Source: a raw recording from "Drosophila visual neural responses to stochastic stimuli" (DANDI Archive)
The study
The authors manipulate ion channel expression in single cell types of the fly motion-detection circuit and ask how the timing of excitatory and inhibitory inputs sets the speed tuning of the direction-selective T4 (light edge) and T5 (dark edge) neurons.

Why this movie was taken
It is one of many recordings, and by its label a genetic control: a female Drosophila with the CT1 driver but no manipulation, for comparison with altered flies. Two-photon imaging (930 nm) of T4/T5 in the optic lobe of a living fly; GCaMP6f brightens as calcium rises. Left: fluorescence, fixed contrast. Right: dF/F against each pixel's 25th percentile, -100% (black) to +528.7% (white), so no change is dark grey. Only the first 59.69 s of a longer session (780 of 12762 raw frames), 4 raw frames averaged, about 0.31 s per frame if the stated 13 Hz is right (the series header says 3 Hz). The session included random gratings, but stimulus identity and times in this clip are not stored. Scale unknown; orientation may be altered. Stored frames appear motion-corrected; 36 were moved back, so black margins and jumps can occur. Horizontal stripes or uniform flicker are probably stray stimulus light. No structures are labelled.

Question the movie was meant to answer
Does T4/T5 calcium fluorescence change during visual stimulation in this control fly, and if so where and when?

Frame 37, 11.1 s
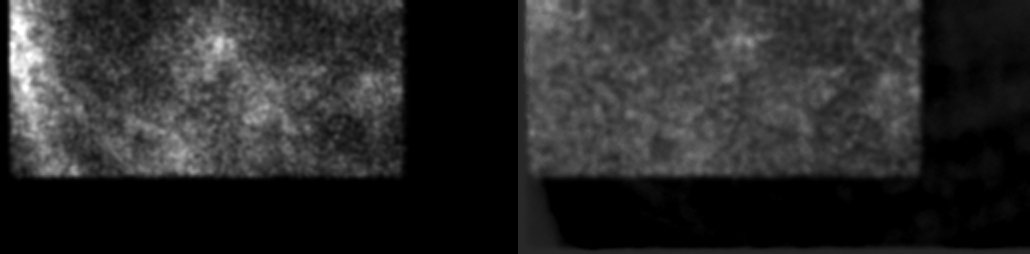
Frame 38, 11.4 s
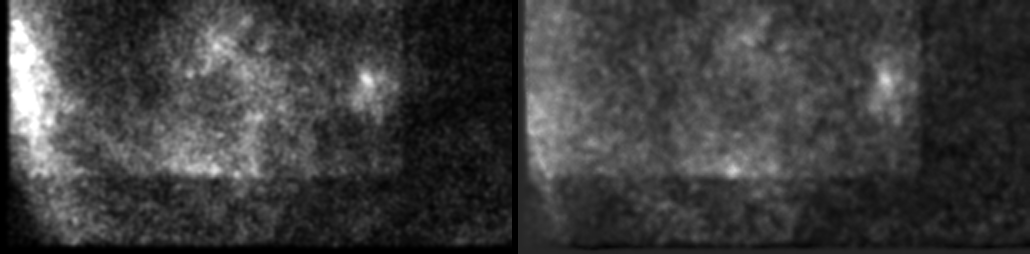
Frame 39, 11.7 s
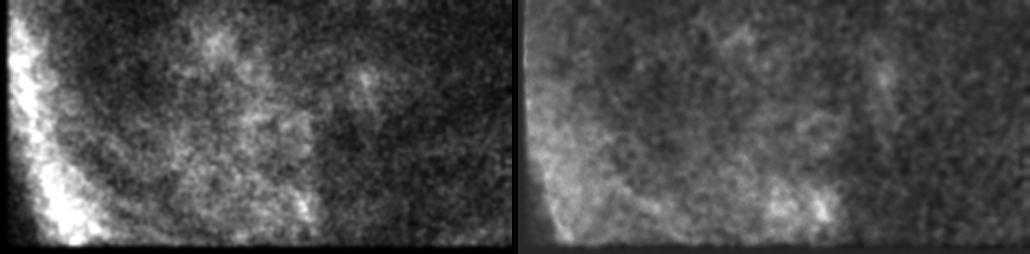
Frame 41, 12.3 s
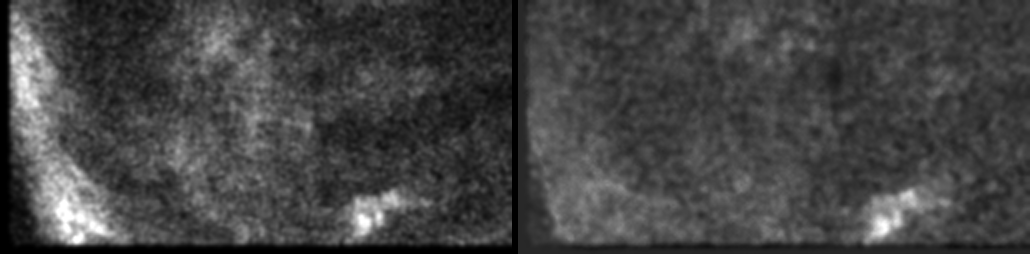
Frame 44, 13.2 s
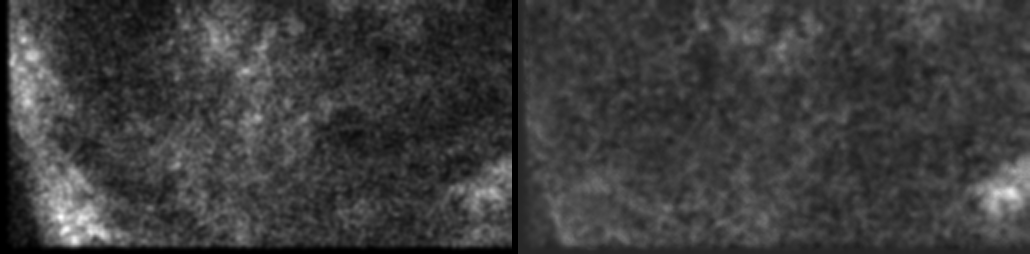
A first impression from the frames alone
The band may light end to end, in opposite order for outward and inward waves. With the inward wave the lower stretch leads (about +200% at 34.2 s while the upper is near +60%) and the upper is near +150% by 34.8 s. At 46.8 s, again inward, raised dF/F is clear in the lower band. With the outward wave the upper stretch peaks at about +175% at 11.4 s and has eased to +130% at 11.7 s, when the lower stretch stands at about +210%. At 23.7 and 59.7 s the upper end also looks brighter. A lagging, uniform somatic echo would not be expected to reverse order. Inference: the band may be retinotopic, either an ordered cell-body rind or a second neuropil layer. Caveat: the lower band was hidden or diluted at 10.8 to 11.4 s, and the upper and lower stretches were mixed with margin at 34.5 s.

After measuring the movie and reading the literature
Edge band brightens in opposite orders, perhaps a map
In one living fly, a bright band of motion-detecting cells at the edge of the image began to brighten from the top when activity swept one way and from near the bottom when it swept the other way, which would fit a band laid out as a map of visual space.

The deciding tests could not be run: there is no stimulus record, no 13 Hz data, no full session and no marker for the band. What follows is limited to one clean sweep in each direction in one fly.

T4 and T5 cells take in visual signals on dendrites in two curved layers and send axons to the lobula plate. These regions are known maps of visual space. Does the curved band at the image edge brighten in an order that flips with sweep direction?

At onset, yes, in 2 of 2 sweeps without displaced frames. In the outward sweep, half-rise moves from frame 77.3 at the top to 79.5 at the bottom. In the inward sweep it moves from about 150.8 near the bottom to 152.7 at the top. Each spans roughly 0.6 s. Usable frames of two displaced sweeps agree in part: at frame 112 the lower band is near +195% and the upper near +50%, and at frames 39-45 the top fades first.

Several measurements do not support an end-to-end wave. In the clean sweeps, peaks and falls follow no matching order, and the outward difference is within noise frame by frame. The lowest segment is out of order in the inward sweep. In the displaced inward sweep the upper band is slightly ahead at frames 108-110. The fifth sweep is truncated; its formal order is bottom first.

The second fly with a measurable band repeats the inward order in 1 of 2 inward sweeps, with slight image shifts; in the other, its lower band barely responds. Neither outward sweep there gives a clean order.

Averaging and displacement did create false dimming in some frames, but not in the two clean sweeps. Row scanning is too fast and has one direction, so it cannot reverse an order. Glow is unlikely beside the upper band, but the gap beside the lower band changes by about a third of the band's signal.

The likeliest explanation is ordinary: a retinotopic T4/T5 compartment swept in opposite directions (about 75%). A simple lagging echo fits poorly, since in the first outward sweep the band fades before the fan peaks, though peaks in the clean outward sweep do not show this. Fan layer selectivity is clear in two sweeps, partial in one and absent in one, so it gives weak support. Whether the band is dendrites or cell bodies is untested.

The nearest paper opened, PMC8769539, maps retinotopic T4/T5 axon terminals. What remains new is the onset order along an unlabelled band. The source paper could not be opened.

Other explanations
1. Ordered cell bodies rather than dendrites (about 30% for band identity): dark rounded spots in the band could be nuclei. Not excluded.
2. Displacement or margin artefact (about 5%): cannot explain the two clean sweeps, where no displaced frame was flagged, but limits every other sweep and other6.
3. Glow from neighbouring tissue (about 10%): beside the upper band the dark gap changes by -7 and +5 raw units in the clean sweeps, against +398 and +305 in the band top. Beside the lower band it changes by +109 and +80, about a third of the band's +352 and +244, so glow or fibre signal is not excluded there.
4. A fixed-lag somatic echo, uniform along the band (about 5%): the onset reversal and the first outward sweep speak against it; the clean outward sweep's peaks do not.
5. Movement in depth (about 5%): would have to reverse with sweep direction. Not directly tested.
6. Averaging, projection or excerpting (under 5% for the reversal): single plane, no projection. Averaging 4 raw frames mixes displaced with undisplaced data and did create false dimming at 34-38 and 113-119. Row scanning takes at most one raw frame (0.25 of a movie frame) and has a fixed direction, so it cannot reverse an order. The excerpt leaves one clean sweep per direction and truncates the fifth.

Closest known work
Nearest: PMC8769539 (passages opened): in vivo GCaMP6f imaging of T4/T5 axon terminals in the lobula plate with moving ON and OFF edges; states T4/T5 are retinotopically organised and plots receptive-field centres. Same: retinotopic T4/T5 calcium. Differs: axon terminals, not this band; no activation order along it in the passages read.
PMC5582866 (passages opened): medulla, lobula and lobula plate are each columnar and retinotopic; T4 and T5 dendrites lie in the innermost medulla and lobula layers. Differs: no wave along the band in the passages read.
PMC12724164 (passages opened): medulla layer 10 and lobula layer 1 approximate curved surfaces, retinotopic, one dendrite of each subtype per column. Would predict an ordered, direction-mixed curved band. Anatomy only.
PMC5047565 (passages opened): topographic responses of T4/T5 terminals in the lobula plate. Differs: no band.
PMC5889347: a lead from memory, cited; could not be opened.
Left as new: only the onset order along this unlabelled band, in one fly. If it is a dendritic layer, the known maps predict it.

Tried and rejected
- Rise order in displaced sweeps: rejected, because the lower band was black or diluted.
- Peak and fall times in the clean sweeps: no matching order, so the claim is limited to onset.
- Single-frame top-minus-bottom difference: within noise for the clean outward sweep.
- Fifth sweep: truncated, and its formal order is bottom first.
- Other movies: only other6 was measurable, and it repeats 1 of 2 inward sweeps and neither outward sweep cleanly. My earlier statement that its inward frames were undisplaced was too strong: the image edge moves.
- Deciding cell bodies against dendrites from averaged texture: undecided.

